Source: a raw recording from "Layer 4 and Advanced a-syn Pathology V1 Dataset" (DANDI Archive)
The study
Alpha-synuclein preformed fibrils, which seed Lewy-like aggregates, were injected into mouse primary visual cortex (V1). Neuronal calcium was then imaged in vivo, in layer 4 at 3-6 months (Scnn1a-Cre:GCaMP8s mice) and at advanced pathology at 11-13 months (Thy1-jRGECO1a mice).

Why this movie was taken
It is one of many recordings collected to follow V1 activity after injection, and was not chosen for what it shows. It is a spontaneous run in live mouse 1157, 6 months after injection; the file does not say whether this mouse received fibrils or was a control. Two-photon imaging of GCaMP8s, mainly in layer 4 excitatory neurons; it brightens when they fire and does not label aggregates. Left: fluorescence, fixed contrast. Right: same field, rise above each pixel's 30th percentile in this clip (dF/F, 0 to +92%); fine speckle is noise, embossed edges are tissue motion. Imaged at 10 Hz, 4 raw frames averaged per movie frame (0.4 s); 150 frames, 0-59.6 s, an excerpt (raw frames 98-697 of 3000). Rigidly aligned and smoothed; no bleaching correction. Brief events are blurred by averaging. Scale not recorded; orientation may be rotated or mirrored.

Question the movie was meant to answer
Which cells, if any, change in fluorescence during spontaneous activity, when, and are any changes isolated or shared across the field?

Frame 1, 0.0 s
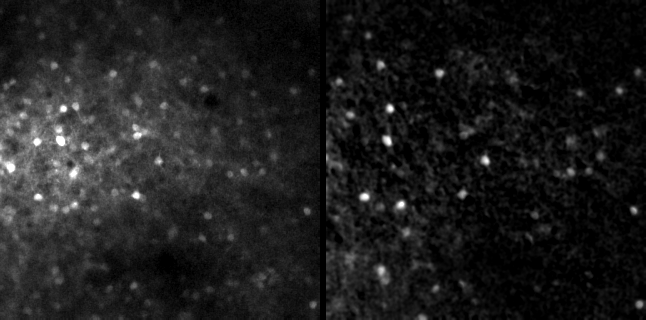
These are mainly layer 4 excitatory neurons of mouse primary visual cortex, the main recipients of visual input from the thalamus, which they pass on to one another and to the upper layers. When a neuron spikes, calcium enters through voltage-gated channels and binds GCaMP8s, so its soma brightens within a fraction of a second and fades as calcium is pumped out. Without an imposed stimulus, firing here probably reflects ongoing thalamic input, recurrent excitation and behavioural state. The recording asks whether cells fire alone or together. In other work, alpha-synuclein aggregates have altered synapses and excitability, but this animal's treatment is not given and aggregates are unlabelled.

The clip opens with the network already active: roughly fifteen to twenty scattered somata stand clearly above their own baselines, while most labelled cells and the surrounding neuropil, the mesh of axons and dendrites, stay near theirs. Active cells lie both within the dense, bright neuropil and far outside it, so this looks like a sparse, distributed subset rather than one local cluster. Some somata are bright in raw fluorescence yet barely raised in dF/F, suggesting high resting signal, from strong expression or sustained calcium, rather than a new burst. One frame cannot tell shared onset from overlapping decays.

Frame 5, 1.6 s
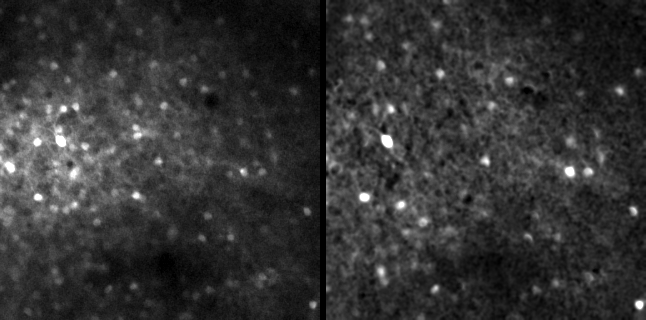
Different layer 4 neurons are rising and falling on their own schedules, while a weaker calcium increase begins to spread through the surrounding neuropil. In the sparsely labelled region, one soma rises strongly by 0.8 s and its close neighbour is clearer by 1.2 s. This staggering could reflect a shared input or chance, and is too coarse to show that one drives the other. A large soma in the dense neuropil brightens by 0.8 s, dips slightly, then climbs to its strongest level at 1.6 s, as expected if renewed spiking adds calcium before the earlier load clears. A mid-field cell dims sharply at 0.8 s and only partly recovers by 1.6 s, so its firing has probably slowed.

At 1.6 s neuropil signal is nearly 20% above its level at 0 s, and the rise covers the whole field, including the dark, poorly labelled zone. Synchronous input to many dendrites and axons is the likely cause, though a small focal shift could contribute: paired bright and dark edges beside some somata show tissue motion.

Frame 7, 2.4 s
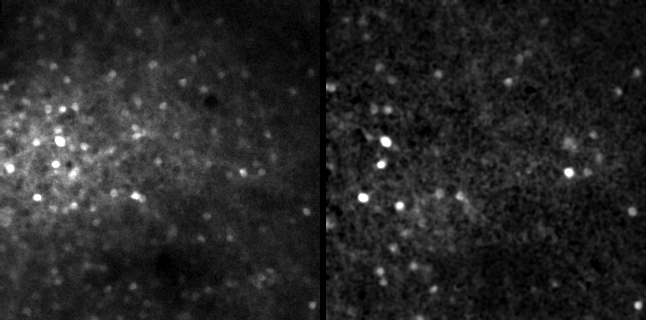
The shared rise is ending while individual neurons keep their own timing. Neuropil calcium eases at 2.0 s, and by 2.4 s it has given back roughly half of its rise over the field, with a slightly stronger patch remaining below the dense neuropil. A brief volley of synaptic input and local firing could do this, but thin processes appear in several places at 2.0 s and then fade, so a small focal shift may have added to the rise.

Against this falling background, a soma just below the large active neuron switches on, visible at 2.0 s and strong by 2.4 s, which suggests a spike burst sustained over several hundred milliseconds. Two weaker somata nearby also brighten. The large neuron stays high, so it is probably still firing or clearing a large calcium load. In the sparse region, the close pair separates: one stays bright while its neighbour fades, so they are not locked together.

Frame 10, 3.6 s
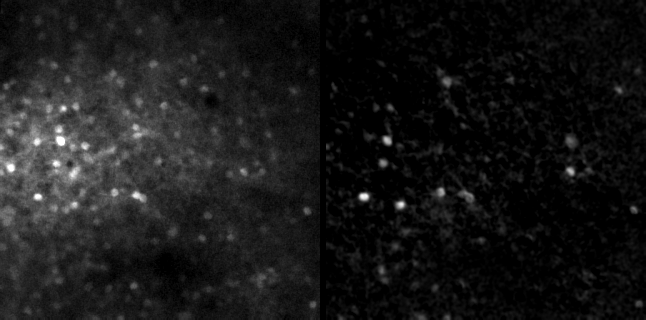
[3.6 s] The network is moving into a quieter phase as several neurons stop or slow their firing and clear calcium. The large neuron and the soma just below it stay strong to 2.8 s, then drop through 3.2 and 3.6 s. The brighter member of the sparse-region pair also falls, and a soma at the far corner of the field nearly reaches baseline. Decay over roughly a second fits GCaMP8s signal after a burst, and the shared timing suggests that common excitatory drive has weakened.

The decline is not uniform. Two somata at the lower edge of the dense neuropil remain well raised, so they are probably still spiking, and a weaker cell beside them holds its level.

Neuropil calcium falls further, to its lowest so far. At 3.6 s, though, thin processes sharpen and a soma above mid-field appears with a process beside it; a small focal shift could explain both, and could exaggerate the background drop, so I would not yet call that soma newly active.

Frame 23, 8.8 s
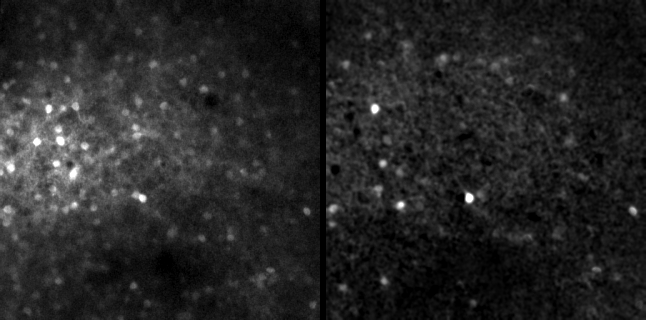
Activity passes from one set of layer 4 neurons to another rather than settling into quiet. A soma at the lower edge of the dense neuropil, barely raised at 3.6 s, is strongly lit by 4.4 s and stays near the top of the scale through 8.8 s. GCaMP8s would normally have decayed well within that time, so this neuron is probably spiking repeatedly. A second soma, in the upper part of the dense neuropil, rises at 4.4 s, dips at 5.2 s, then climbs to become strong from 7.2 s, as successive bursts would do.

Of the two lower-edge somata raised earlier, one clears by 6.4 s while the other persists. The large neuron fades gradually, although the soma below it recovers. The corner soma lights up briefly around 5.2 s. The soma above mid-field remains compact at 4.4 s without its process, favouring real activity.

At 8.8 s, neuropil signal rises broadly, least over the poorly labelled zone, suggesting a new shared volley of input. Several somata stay dark against it, so not every cell body joins in.

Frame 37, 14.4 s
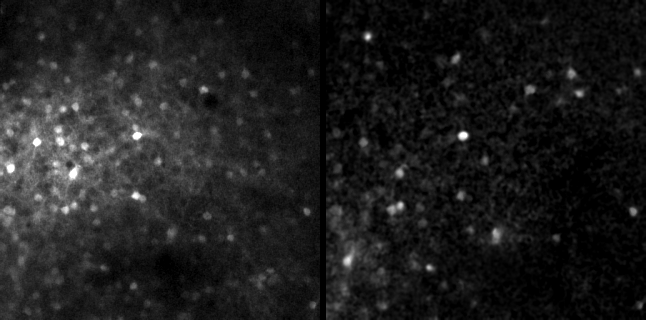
The active set keeps turning over, with long firing episodes in a few layer 4 neurons while others hand off. The lower-edge neuron that was strongest at 8.8 s loses its calcium over about two seconds as the soma touching it rises. Both are visible side by side at 10.8 s, so this is two cells with different timing, not one displaced by motion. The upper dense-neuropil soma has also faded by 10.8 s.

A mid-field soma switches on by 9.6 s, climbs, and remains strong to 14.4 s, while another lower-edge soma stays bright to 13.6 s before weakening. Both outlast a single GCaMP8s transient, implying repeated spiking.

Neuropil calcium falls by 10.8 s, rises at 13.6 s and drops again over most of the field by 14.4 s. At that moment six somata in different places rise together within 0.4 s, and against the general fall a diffuse patch of neuropil brightens near the field's edge below the dense neuropil. Shared drive to a scattered group fits this. Tissue motion shows at 13.6 s, but inactive tissue stays matched between 14.0 and 14.4 s, so a focal shift is less likely.

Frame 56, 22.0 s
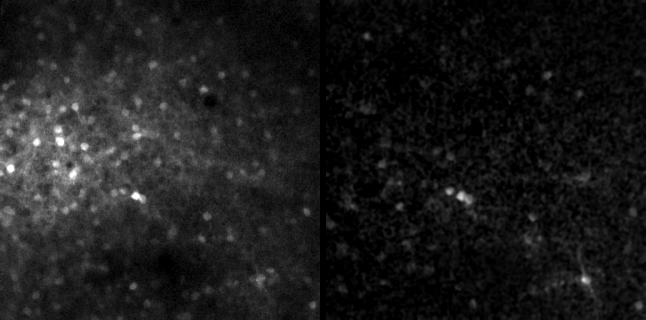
The long-firing neurons wind down, and activity passes to a small local group. The mid-field soma stays strong to 15.6 s, then loses calcium gradually and nears baseline by 20.8 s, so its spiking probably tapered off. Of a touching pair at the lower edge of the dense neuropil, both fade, but one alone rebounds, peaking at 19.2 s, again showing independent timing.

A lower-edge neuron that had idled at a modest level surges by 20.4 s, and an adjoining soma rises weakly; by 22.0 s three neighbours stand in a row. Shared input or local excitation could explain this, but the sampling cannot separate them.

Neuropil signal rises near 18.4 to 18.8 s and again at 20.4 to 20.8 s, with embossed texture that makes motion a contributor. By 22.0 s most somata are dim, while a neuron in the sparse region appears with processes on opposite sides. A burst could load its dendrites with calcium. Neuropil around it is raised more than in the dense region, which suggests local activity, although a focal shift could still help reveal the processes.

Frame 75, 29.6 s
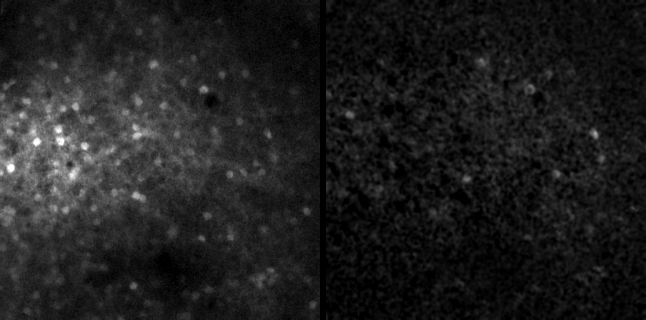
The network drops into its quietest stretch so far, broken by one local burst of activity. Neuropil signal falls twice across the whole field, by nearly 20% from 22.4 to 23.2 s and again from 26.4 to 28.4 s. Bright inactive somata dim less than the neuropil around them, so a pause in shared synaptic activity probably contributes, and light loss alone would not explain it. Few somata stand out even against this lower background, so firing has thinned too.

In the lower-edge row, the soma that led at 22.0 s fades first as its touching neighbour becomes the brighter by 22.4 s, then both near baseline by 25.6 s. The sparse-region neuron and its processes dim by 23.2 s.

At 25.6 s, two neighbouring somata in the dense neuropil light up with a branching process and haze around them. The haze stays local, so a small group and its neurites probably share excitation. The neurites clear by 27.2 s, while the two somata fade more slowly. A soma at the field's far edge, raised by 25.2 s, also fades. By 29.6 s neuropil signal has returned broadly, with few active somata.

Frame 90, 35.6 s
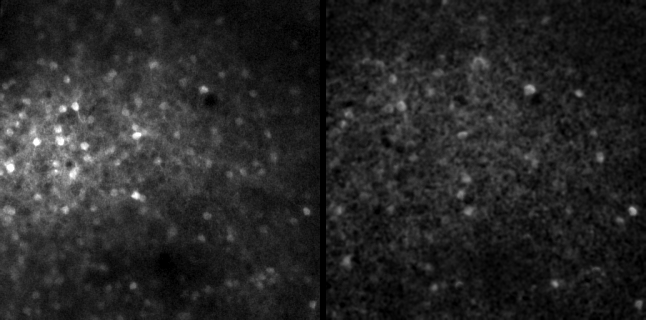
The layer 4 network comes out of its quiet stretch in two steps: a few neurons fire first, then cells across the field join. The near-total darkening of dF/F from 30.0 to 31.2 s is another field-wide dip, with neuropil about a quarter below its level at 29.6 s. Bright inactive somata dim somewhat less, so a pause in shared neuropil activity is probably part of it, although lost light may add to it; display at zero hides how low each cell goes.

With neuropil still low, two nearby somata at the lower edge of the dense neuropil brighten by 32.8 s and stay weakly raised at 33.6 s, when a mid-field soma joins, so local firing precedes any broad rise. Embossing at 34.4 s shows tissue motion and hides what follows.

By 35.6 s neuropil signal is about 20% above its level at 34.0 s across the whole field, and somata as far apart as the dense neuropil and the sparse region stand out. Shared thalamic or arousal-related drive could do this, though the preceding motion may contribute. An upper dense-neuropil soma shows a process beneath it, perhaps a dendrite loaded during a burst.

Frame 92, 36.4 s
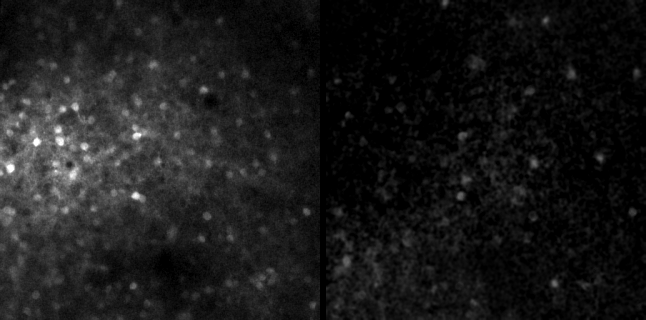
The shared rise collapses within 0.8 s, while a few layer 4 neurons keep firing through it. Neuropil signal eases at 36.0 s and by 36.4 s is about 10% below its level at 35.6 s, back near baseline in the dense and sparse regions, leaving a weak haze at mid-field and in the lower corner on the dense-neuropil side. That speed is possible for GCaMP8s once a synchronous volley ends. Inactive cells keep the same pattern and stay aligned, so a focal shift is an unlikely cause, and the uneven fall points to neuropil calcium.

Somata follow different courses. The upper dense-neuropil neuron dims and its process disappears, as do the neuron beside the round unlabelled spot and one in the sparse region, so their firing probably stopped. Of two neighbours at the dense neuropil's lower edge, one peaks at 36.0 s and fades while the other holds its level. Two well-separated somata toward the sparse side become clearer by 36.4 s against the falling background, favouring spiking of their own over neuropil contamination.

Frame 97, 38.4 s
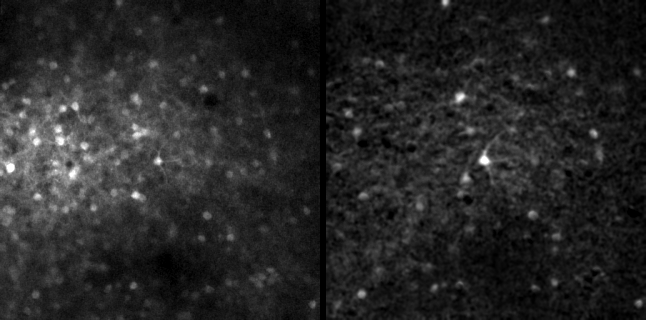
A mid-field layer 4 neuron enters a strong firing episode, and calcium becomes visible in its dendrites as well as its soma. The cell is barely detectable at 36.8 s, shows a dim soma and processes from 37.2 s, then brightens sharply at 38.0 s and stays strong at 38.4 s, with several processes radiating from it, one long and curved. Spikes that propagate back into the dendrites and open calcium channels there could do this, perhaps with synaptic input. The tissue stays aligned from 36.4 to 38.0 s and inactive cells keep their pattern, so a focal shift is a weaker explanation, though a small displacement at 38.4 s could change which branches are seen.

Other neurons join close together. At least five well-separated somata, including one in a corner and one in the upper dense neuropil, rise sharply between 36.4 and 37.2 s, then part ways: the corner soma weakens from 37.6 s, while the upper one peaks around 37.6–38.0 s and eases. Neuropil signal rises only about 7%, so shared drive probably reached a scattered subset rather than the whole field.

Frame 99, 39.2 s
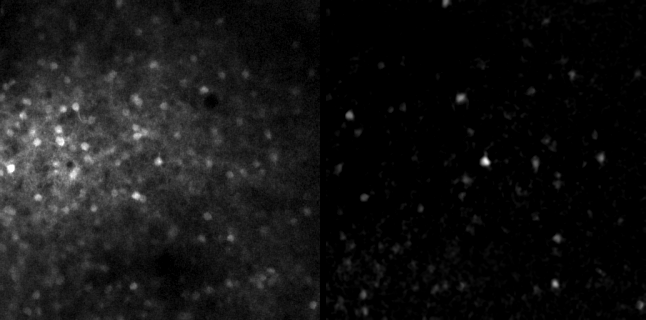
The mid-field neuron keeps a high calcium load in its soma while its dendritic signal retreats. By 38.8 s the long curved process is cut back to a stub and the lower one is gone, though a faint side process remains. Thin dendrites can clear calcium faster than a soma because they have more membrane per volume, but a small displacement could hide them as quickly, and some somata look crescent-shaped at this moment.

The active set turns over again. The upper dense-neuropil soma weakens, as does one between the mid-field cell and the sparse region, while an elongated soma beside the mid-field cell and another in the sparse region rise at 38.8 s and persist.

At 39.2 s neuropil signal drops about 13% across the field within 0.4 s, the start of another dip like those in the quiet stretch. A pause in shared activity could do this, since calcium clears quickly from thin processes, but the inactive somata dim about as much in this first step, so some lost light cannot be excluded. Somata still visible through it, including the mid-field cell, are well above baseline.

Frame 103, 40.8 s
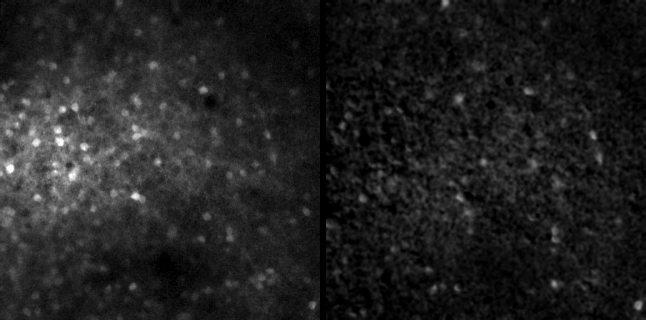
The mid-field neuron is coming out of its firing episode and clearing its calcium. Its soma dims from 39.2 to 40.0 s roughly in step with the tissue around it, so it probably held its calcium through the dip. It then keeps falling as the background returns, and by 40.8 s it is only weakly raised, so that later drop is its own. A soma above it dims at 39.6 and 40.0 s but recovers at 40.4 s, suggesting that its calcium outlasted the dip.

The dip is deepest at 40.0 s and spares no region. Neuropil ends about 23% below its level at 38.8 s while bright inactive somata fall about 18%, more than a neuropil change alone might give but less than uniform light loss would, so a shared pause with some optical loss is a fair reading. It lasts about as long as the one at 30.0–31.2 s. The haze at 40.8 s is embossed across the dense neuropil, with a dark edge beside one lower-edge soma, so tissue motion is likely and I would not read it as a clear volley. The soma beside the round unlabelled spot and the corner soma are clearer now, perhaps from new firing.

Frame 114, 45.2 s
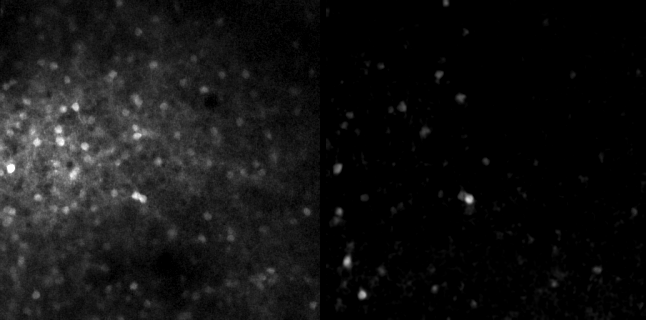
Local firing resumes at the edge of the dense neuropil while the wider network stays uncoordinated. A soma below the dense neuropil, near the field's edge, is strong by 41.6 s and stays so through 44.4 s, long enough to imply repeated spiking. Around it, neuropil calcium rises at 43.2 and 43.6 s and clears by 44.4 s. The patch is local, so nearby axons and dendrites were probably active together, though the soma lit up first and need not have driven them. The soma above mid-field strengthens by 42.4 s and then eases.

At 44.4 s one member of a touching pair at the dense neuropil's lower edge brightens sharply and its neighbour is less raised, fitting a fresh burst in mainly one cell.

At 45.2 s neuropil signal drops about 16% across the field within 0.4 s, another shared dip, from a pause in neuropil activity, lost light or both. Against it, that burst cell stays bright and another edge soma, weaker at 44.4 s, becomes strong, so its calcium really rose.

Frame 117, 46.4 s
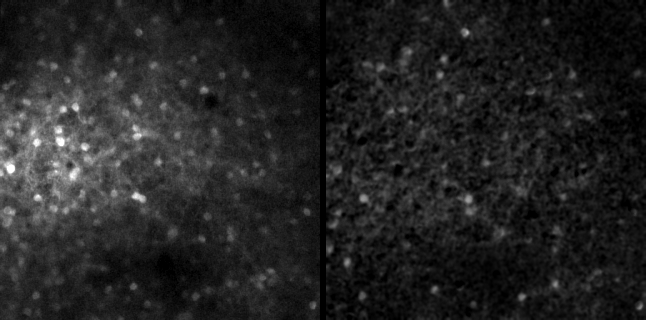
The burst cell at the dense neuropil's lower edge is ending its episode and clearing calcium, a change that can be separated from the field-wide dip. At 45.6 s the dip is deepest, yet this soma and two near the field's edge still stand out. All three are weaker by 46.0 s and only moderately raised at 46.4 s, although the background is returning, so their calcium probably fell within about a second, as expected once spiking slows. A soma above mid-field holds through 46.0 s and then fades too.

Other neurons go the opposite way. A soma near the upper margin strengthens from 46.0 s, and one at the lower edge of the dense neuropil stands out at 46.4 s, so activity probably passes to different, separated cells.

Neuropil signal regains about 20% from 46.0 to 46.4 s across the field, while bright inactive somata regain less, so renewed shared activity probably contributes along with any recovered light. Its mottled texture and dark cell-sized spots show tissue displacement, which could help reveal some newly visible somata.

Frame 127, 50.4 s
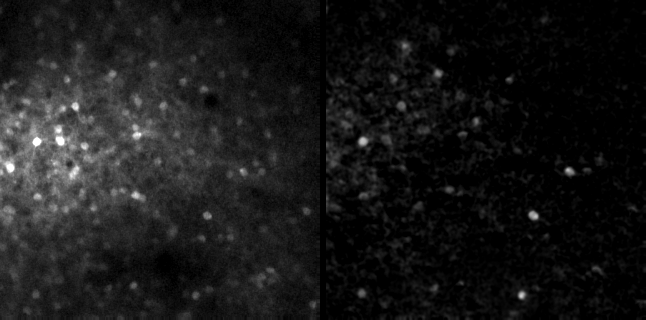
Firing passes to a few widely separated layer 4 neurons while the surrounding neuropil quiets. A broad neuropil rise at 46.8 to 47.2 s covers the whole field and may be a shared volley following the dip. One dense-neuropil soma appears then as a ring, as expected for cytoplasmic GCaMP8s kept out of the nucleus, though motion could also outline it; the ring is gone by 47.6 s.

A nearby dense-neuropil soma then switches on, becomes strong by 48.4 s and stays raised to 50.4 s, implying repeated spiking. Two brief responders, one in the sparse region and one at the field's edge, are strong at 47.2 to 47.6 s and weaken by 48.4 s. Another sparse-region soma rises next, peaks at 49.2 s and eases, while one nearer mid-field strengthens from 49.2 s. These staggered courses suggest largely independent timing, though a slight change in the tissue pattern at 48.0 s could help reveal some of these cells.

By 50.4 s neuropil signal is low on the sparse side but still slightly raised in the upper dense region. Uniform light loss would not leave that difference, so neuropil activity has probably faded unevenly; the surviving somata are truly raised.

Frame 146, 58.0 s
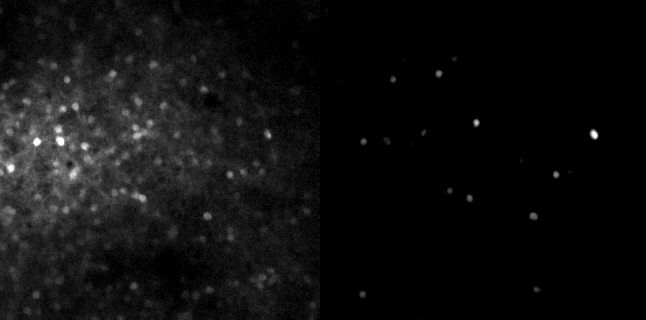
Several layer 4 neurons sustain or repeat their firing while others join only briefly. A further field-wide dip of about 11% passes at 50.8–51.2 s without stopping them. In the sparse region, one neuron is strong at 52.8 s, weak at 54.4 s, then strong from 55.6 to 58.0 s, probably two spike bursts. Nearby, one soma is strong at 51.2 to 52.0 s and the cell beside it joins at 52.0 s; the first fires again at 54.4 s, then fades as its neighbour becomes strong by 55.6 s, so they alternate and overlap rather than pass activity once. A third sparse-region soma stays raised throughout, implying ongoing spiking.

At 56.4–56.8 s, two upper dense-neuropil somata and one at the lower edge brighten sharply as neuropil calcium is raised. Shared input may have recruited them together, but other somata stay dark and this sampling cannot order their onsets.

From 57.2 s the whole field dips again, reaching about 23% below 56.8 s in neuropil at 58.0 s, while bright inactive somata fall about 17%. A shared pause, with some lost light, fits that better than light loss alone. About a dozen scattered somata still show through, so they truly hold raised calcium.

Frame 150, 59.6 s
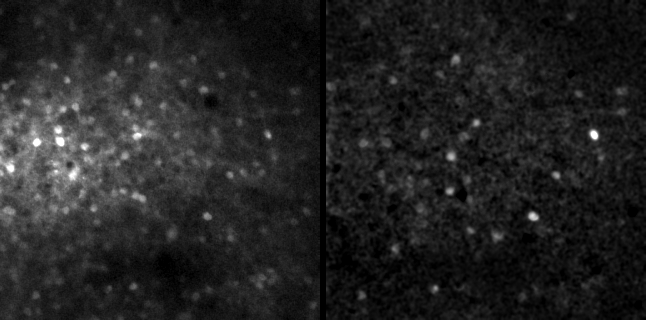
The clip ends as it began, with a scattered subset of layer 4 neurons holding raised calcium and handing activity on. The field-wide dip stays deepest to 58.4 s and lifts by 59.6 s, so somata that dim while the background returns have probably slowed their spiking and cleared calcium: an upper dense-neuropil soma, one above mid-field and one in the sparse region. A mid-field soma does the opposite. Undetectable at 58.4 s, it is strong by 59.2 s and outshines its neighbours, too selective for a recovering background alone, so it probably fired a new burst. The brightest sparse-region neuron persists throughout, suggesting repeated spiking.

At the dense neuropil's lower edge, one of two neighbours gains as the other fades from 58.8 s; the dark edge between them at 59.6 s shows motion, so that contrast is partly exaggerated. Neuropil signal climbs by about a third as the dip lifts, and bright inactive somata by less, so renewed shared activity probably contributes beside any returning light. Across the minute, somata fire mostly in staggered episodes with a few small joint onsets, while the neuropil rises and falls across the whole field.

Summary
Layer 4 excitatory neurons of visual cortex receive thalamic input and excite one another. Spikes admit calcium, which GCaMP8s reports. With no imposed stimulus, a changing minority of neurons fired through most of the minute. About fifteen to twenty somata were active at 0 s, then activity passed between cells, including touching neighbours (8.8–10.8 s). Some episodes lasted several seconds, as in a lower-edge neuron (4.4–8.8 s) and a mid-field neuron (9.6–15.6 s), implying repeated spiking. Small scattered groups switched on almost together at 14.4, 36.8–37.2 and 56.4–56.8 s. Activity thinned from about 23 to 32 s, apart from a local burst at 25.6 s, then recovered from 32.8 s. At 38.0 s another mid-field neuron became strongly active, with visible dendrites. Neuropil fluctuated across the whole field: it rose at 1.6, 8.8, 13.6 and 35.6 s and dipped by 11–25% near 23, 27, 31, 40, 46, 51 and 58 s. Bright inactive somata fell less than neuropil in the dips, so light loss alone does not explain them; a pause in shared activity probably contributes.

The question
The movie answers this partly. It shows clearly that scattered somata change and that the active set turns over: compare 0.0, 8.8, 36.4, 45.2 and 59.6 s. Most somatic changes look isolated or staggered. The lower-edge touching pair often diverges, and selected somata stay bright through the 45.2 s dip. Shared change is strongest in neuropil, with a few groups of joint somatic onsets; how much of the neuropil change is calcium is less secure because of motion and possible optical loss. In other V1 recordings, in layer 2/3, neuropil signal is also far more coherent across the field than cells are (PMC5519560). Averaging to 0.4 s prevents ordering of fast onsets, and a within-clip baseline can hide steady firing. One animal of unstated treatment says nothing about alpha-synuclein effects.

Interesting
1. Two touching neurons at the dense neuropil's lower edge repeatedly differ: one hands to the other at 8.8–10.8 s, the order reverses at 20.4–22.4 s, and at 44.4 s one outshines the other. They could receive different inputs or inhibit each other indirectly through interneurons. I am confident that they differ, but not that they compete. Cross-correlating their neuropil-corrected traces over all 3000 raw frames, against time-shifted controls, would test this.

2. The mid-field neuron's processes appear with its rising soma at 37.2–38.4 s and retreat by 38.8 s while its soma stays bright. Dendrites may load during bursts and clear faster. Confidence is moderate: inactive tissue kept its pattern, but a small displacement at 38.4–38.8 s could hide branches. Faster imaging of several planes, with a calcium-insensitive red marker, would separate these.

3. The field-wide dips recur seven times, 3–9 s apart, each lasting roughly 1–2.5 s; another run of this mouse and one of a different mouse fluctuate similarly. They could reflect a real neuropil pause, absorption by dilating vessels or instrument light loss. In calcium-insensitive GFP imaging of V1, the average change at running onset was only about 1% (PMC12119086), far smaller than these dips. I am sure of the dips and favour a pause with some optical part. A red reference signal, vessel diameter and locomotion or pupil records would distinguish them.

